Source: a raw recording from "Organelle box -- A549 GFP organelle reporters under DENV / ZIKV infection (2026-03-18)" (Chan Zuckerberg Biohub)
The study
Live A549 human lung adenocarcinoma cells, each well carrying one GFP-tagged organelle marker, were imaged in 3D every 6 h on a spinning-disk confocal. Two wells per marker were left uninfected, one received dengue virus and one Zika virus. Nobody chose this recording for what it shows, so it may be uneventful.

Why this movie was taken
It is one field of uninfected control well A6, for comparison with the infected wells; the RAB11A set has 18 uninfected, 9 dengue and 9 Zika fields. Left: GFP-tagged RAB11A, marking recycling endosomes, as a maximum projection that may not span the cells' whole depth. Right: label-free phase of the same field, one plane, reconstructed from brightfield. There are only 4 frames, at 0, 6, 12 and 18 h after the first, so cells can move, divide or detach unseen between them. Scale 0.353 µm per pixel. GFP is shown with gamma 0.7 and fixed contrast; the brightest parts can saturate. Bleaching, drift and focus are uncorrected. Virtual-stain channels are not shown. Fields of one well may overlap and are not independent replicates.

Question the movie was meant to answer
Without virus, how do the RAB11A signal and the cells' number, shape and arrangement compare across the four time points?

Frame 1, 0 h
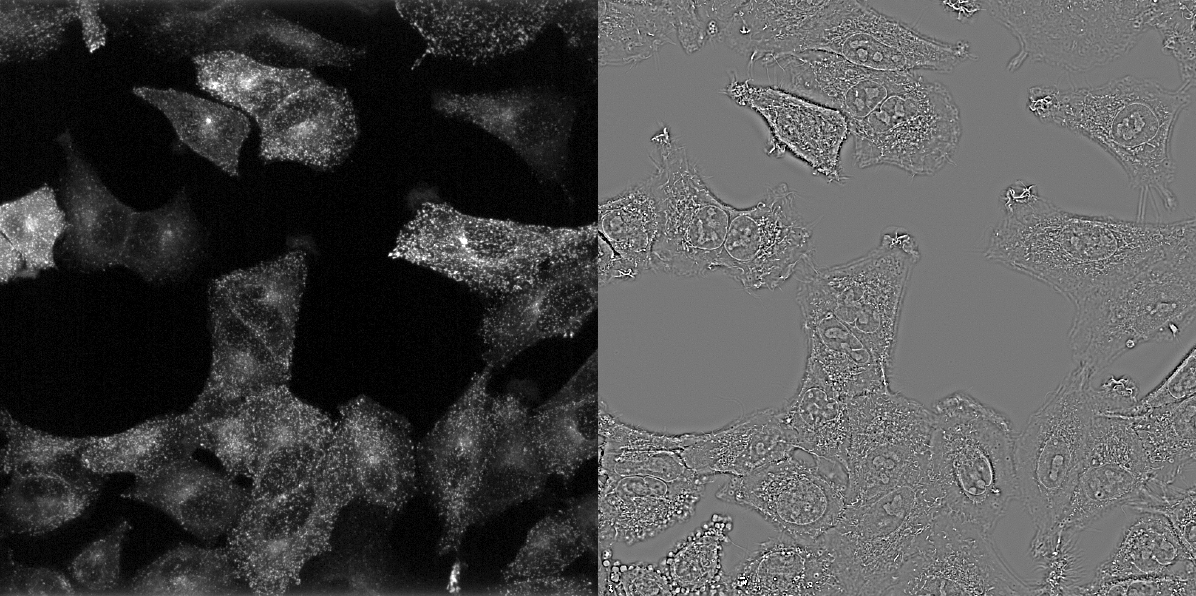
These A549 cells, an epithelial line from a lung adenocarcinoma, constantly internalise membrane and receptors and must return much of that material to the surface. RAB11A is a small GTPase that, when GTP-bound, recruits motor adaptors and tethers to recycling endosomes. In other work these carriers gather around the centrosome and travel out along microtubules and actin to the plasma membrane. Without virus, this well shows how much that system and the population vary on their own over 18 h, the baseline for the dengue and Zika wells.

At the start the cells are subconfluent, spread and adherent, joined in patches with open substrate over about a third of the field. Phase shows intact nuclei with nucleoli, and tufted tips and fine fibres at some cell ends, probably ruffles or retracting tails of motile cells. No cell is clearly rounded for mitosis, but two compact neighbours at the edge of the largest patch are rimmed with round, bleb-like bodies. They may be respreading after division or be stressed; nothing here reports which.

RAB11A sits on scattered puncta reaching the cell edges, and many cells add a juxtanuclear cluster, likely the pericentrosomal recycling compartment; it is especially compact in one tapered, phase-dense cell. Signal also lines some cell contacts, which could be recycling to junctions or simply overlapping membrane. Brightness differs severalfold between neighbours, most likely unequal expression of the tagged protein, though cell thickness contributes.

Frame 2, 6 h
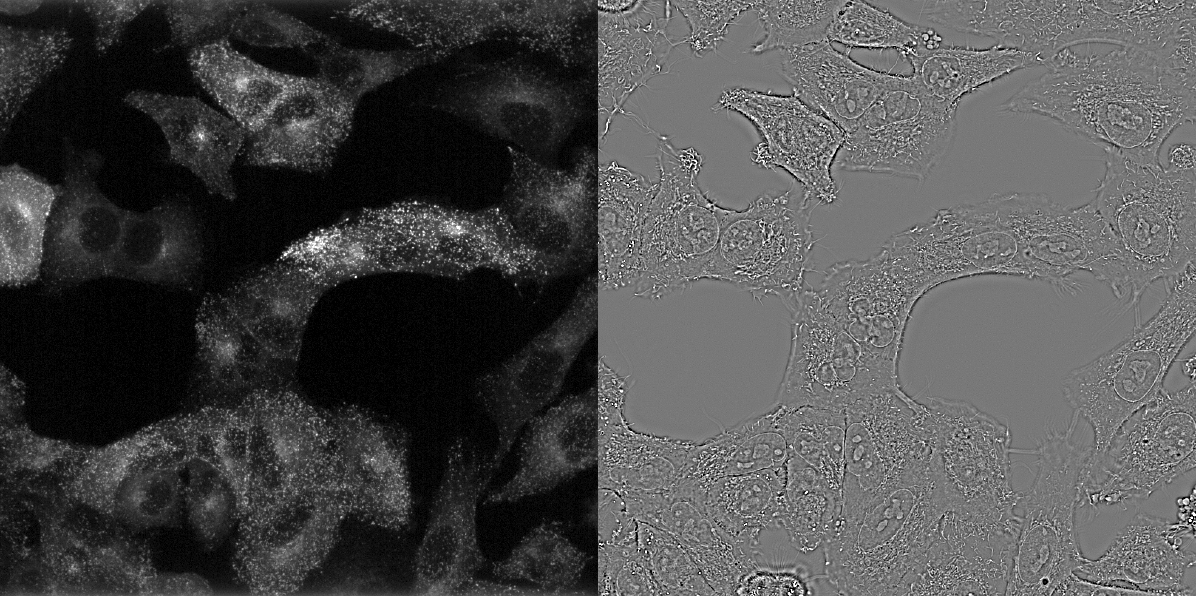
The cells stay adherent but rearrange substantially, as motile epithelial cells do when neighbours pull on each other without fixed positions. The brightest RAB11A cell has left its old place, and an equally bright, arched strip now bridges the open substrate to the central column. Phase shows two nuclei in this strip, and RAB11A forms two juxtanuclear clusters, where the visible part of the parent-like cell had one of each. It probably divided unseen, with both daughters inheriting tagged protein and rebuilding a recycling compartment, although a second bright cell moving in from beyond the field remains possible. The strip's smooth, concave free edge suggests contractile actin under tension.

RAB11A signal at the end contacting the column is about twice that at the far end, which could be recycling toward an advancing edge or just thicker cytoplasm. The tapered cell keeps its compact cluster. The dim pair now shows nuclei as clear voids and less distinct clusters, a change that altered focus could explain.

In the largest patch, one dim cell with a single nucleus has been replaced by two dim cells side by side, each with its own RAB11A cluster, probably another unseen division. The bleb-rimmed cells are gone and flat cells occupy their place, so either they respread or others moved in. Two phase-dense, rounded cells are cut by the field's edges; the better seen is flanked by fine fibres, so it is probably entering mitosis, though detachment is possible.

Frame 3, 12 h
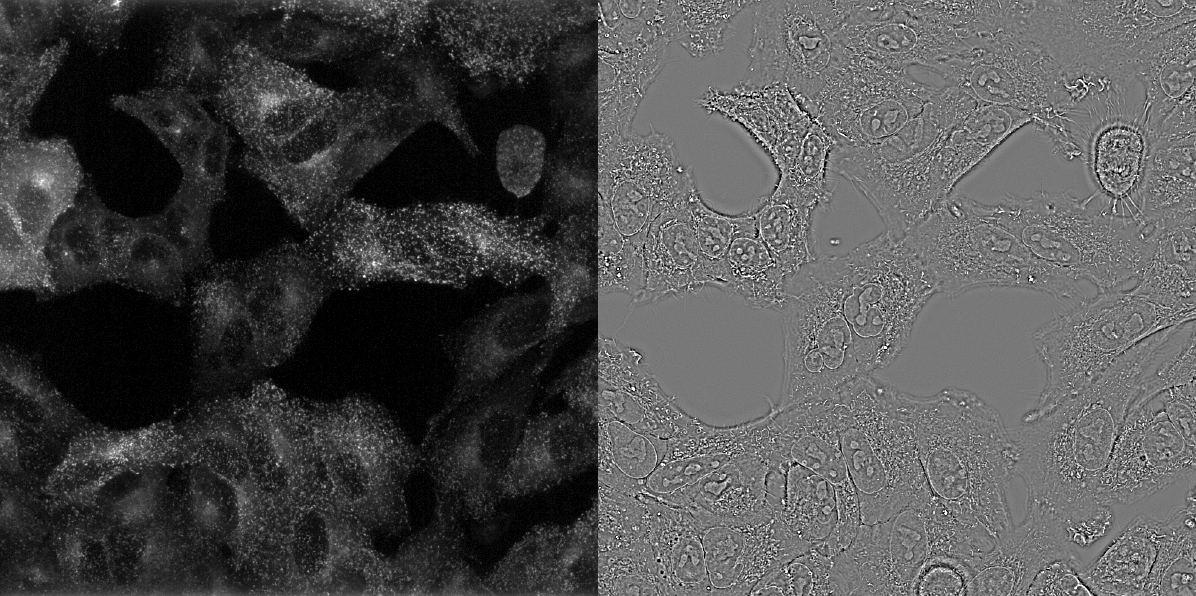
The population is proliferating as well as spreading, so neighbouring patches are joining across the open substrate. Near the upper right, a cell has rounded but stays tethered by radiating retraction fibres, the typical posture of mitosis. Its RAB11A signal fills the compact body without an evident juxtanuclear cluster; the endosomes may have dispersed, but rounding also stacks them in projection. A second rounded cell at the lower edge may be mitotic too.

Where the dim pair lay, phase now shows about four nuclei, and the tapered cell's place holds two. All share similarly low RAB11A, so unseen divisions are likely, though migration could contribute. The smaller clusters there fit division of the recycling compartment between daughters, and these cells now form a continuous arch.

The bright pair has shortened, broadened and met the upper patch. Its puncta are less crowded at one end, so that polarity was temporary, probably following changing cell shape and contacts.

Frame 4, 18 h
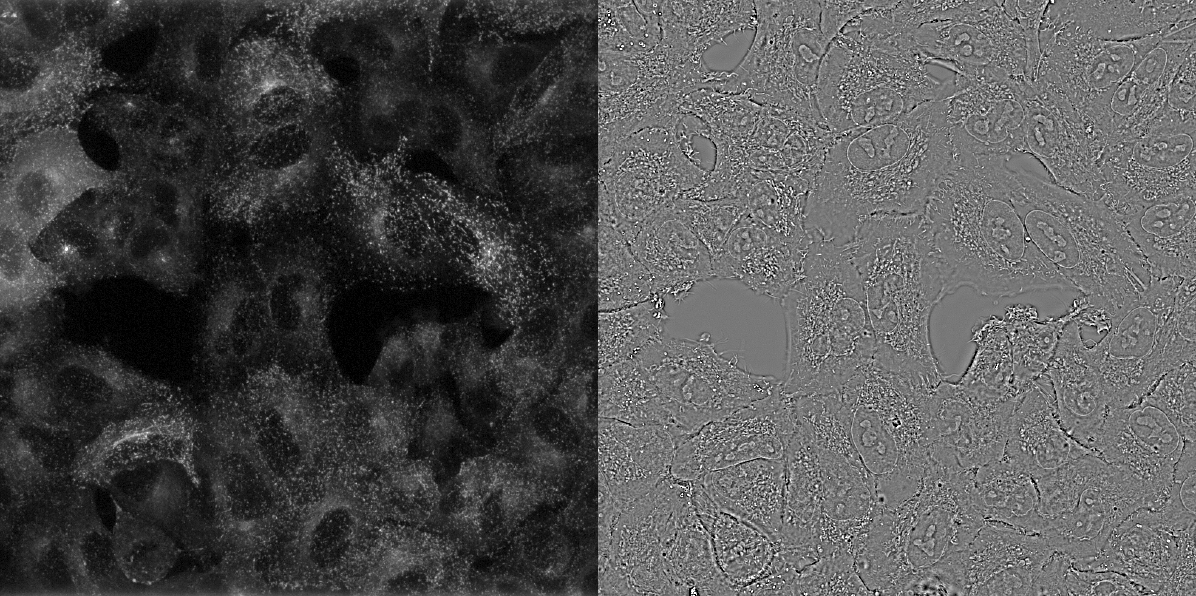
The uninfected cells have nearly closed their monolayer: division and spreading have left open substrate over less than 5% of the field, in two larger gaps and a few small openings. The tethered round cell is gone, and flat cells with nuclei occupy its neighbourhood. It probably finished mitosis and respread, though its daughters cannot be identified with confidence.

The bright pair has turned and extended a thin, RAB11A-poor margin toward the central gap. Its nuclei now lie side by side, with a RAB11A cluster on the outer flank of each, as expected of two cells each keeping a recycling compartment. Its bright puncta are sparser, so short streaks stand out, but the puncta are on average no more elongated or better aligned than at 12 h; the carriers have thinned out rather than clearly changed form.

The clearest change of form is in the largest patch, where a brighter cell curves around a dim neighbour and its RAB11A gathers into a line about 15 µm long, on the side of the nucleus away from that neighbour. This may be a bundle of recycling tubules or endosomes lined up on microtubules. At the central gap's opposite edge, compact, phase-dense cells with ragged borders and diffuse RAB11A are probably ruffling or newly respreading, though thickness and focus contribute to the blur.

Juxtanuclear clusters persist, including a compact one among the dim former-arch cells. Across 18 h, crowding and cell shape changed more than RAB11A's basic organisation: peripheral puncta, variable perinuclear clusters and uneven expression remain the control pattern.

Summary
RAB11A helps recycling endosomes return internalised membrane and receptors to the cell surface. In other work, these carriers travel between a pericentrosomal compartment and the periphery. Here, uninfected A549 cells kept that general layout while they moved, multiplied and filled the substrate.

At 0 h, spread cells formed separate patches, with RAB11A on scattered puncta and variable juxtanuclear clusters. By 6 h, a strip with two nuclei and two clusters had replaced the brightest cell nearby, and two dim cells had replaced one in the largest patch; both suggest unseen divisions. At 12 h, one cell was rounded on retraction fibres, probably in mitosis, without an evident RAB11A cluster, and the dim cells beside the open substrate formed a connected arch with more nuclei. By 18 h, the rounded cell was gone, probably respread, and the layer was nearly closed. The bright pair had turned and spread with sparser puncta, and one other cell had gathered its RAB11A into a long line. Proliferation and spreading therefore reshaped the population more than they reorganised its recycling system.

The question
The movie answers this partly. Nuclei rise from roughly 30 to nearly 50 by eye, and open substrate falls from about a third of the field to under 5%, although migration across the field edges prevents a true division count. Cells change from separated, often tapered forms to a crowded, flattened sheet; rounding is brief and local, seen at 6 and 12 h. RAB11A remains punctate, with variable clusters and uneven expression, in all four frames. Its brightest puncta become steadily scarcer from the first interval on, to less than half their starting density per cell area, while mean signal over the cells falls only about a fifth. Three other uninfected fields, from both control wells, also lose bright puncta, so this loss belongs to the baseline and should not be read as a virus effect. Bleaching, focus, thinner cells and dilution by division could each contribute and cannot be separated.

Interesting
1. Expression may be inherited. The probable daughters are both bright at 6 h and stay adjacent through 18 h, which fits inherited tagged protein plus a stable expression level. Confidence is moderate; imaging every 10 min with nuclear tracking would establish lineage.

2. At 18 h one brighter cell's RAB11A forms a line about 15 µm long beside its nucleus, unlike the broad cluster in what is probably the same cell at 12 h. It may be a bundle of recycling tubules or endosomes lined up on microtubules. Confidence is low; fast imaging with a microtubule label, before and after nocodazole, would distinguish these.

3. That cell curves around a dim, smooth-edged neighbour, and a similar dim cell has lain against it since 6 h. The dim neighbour is therefore probably a long-standing contact, not a newly divided cell, and the line lies on the far side of the nucleus, so it is not squeezed between the two. The bright cell may be bending its nucleus and recycling compartment to fit as crowding grows. Confidence is low; full-depth 3D stacks with membrane and centrosome labels, plus frequent imaging, would show which cell lies on top and where the centrosome sits.

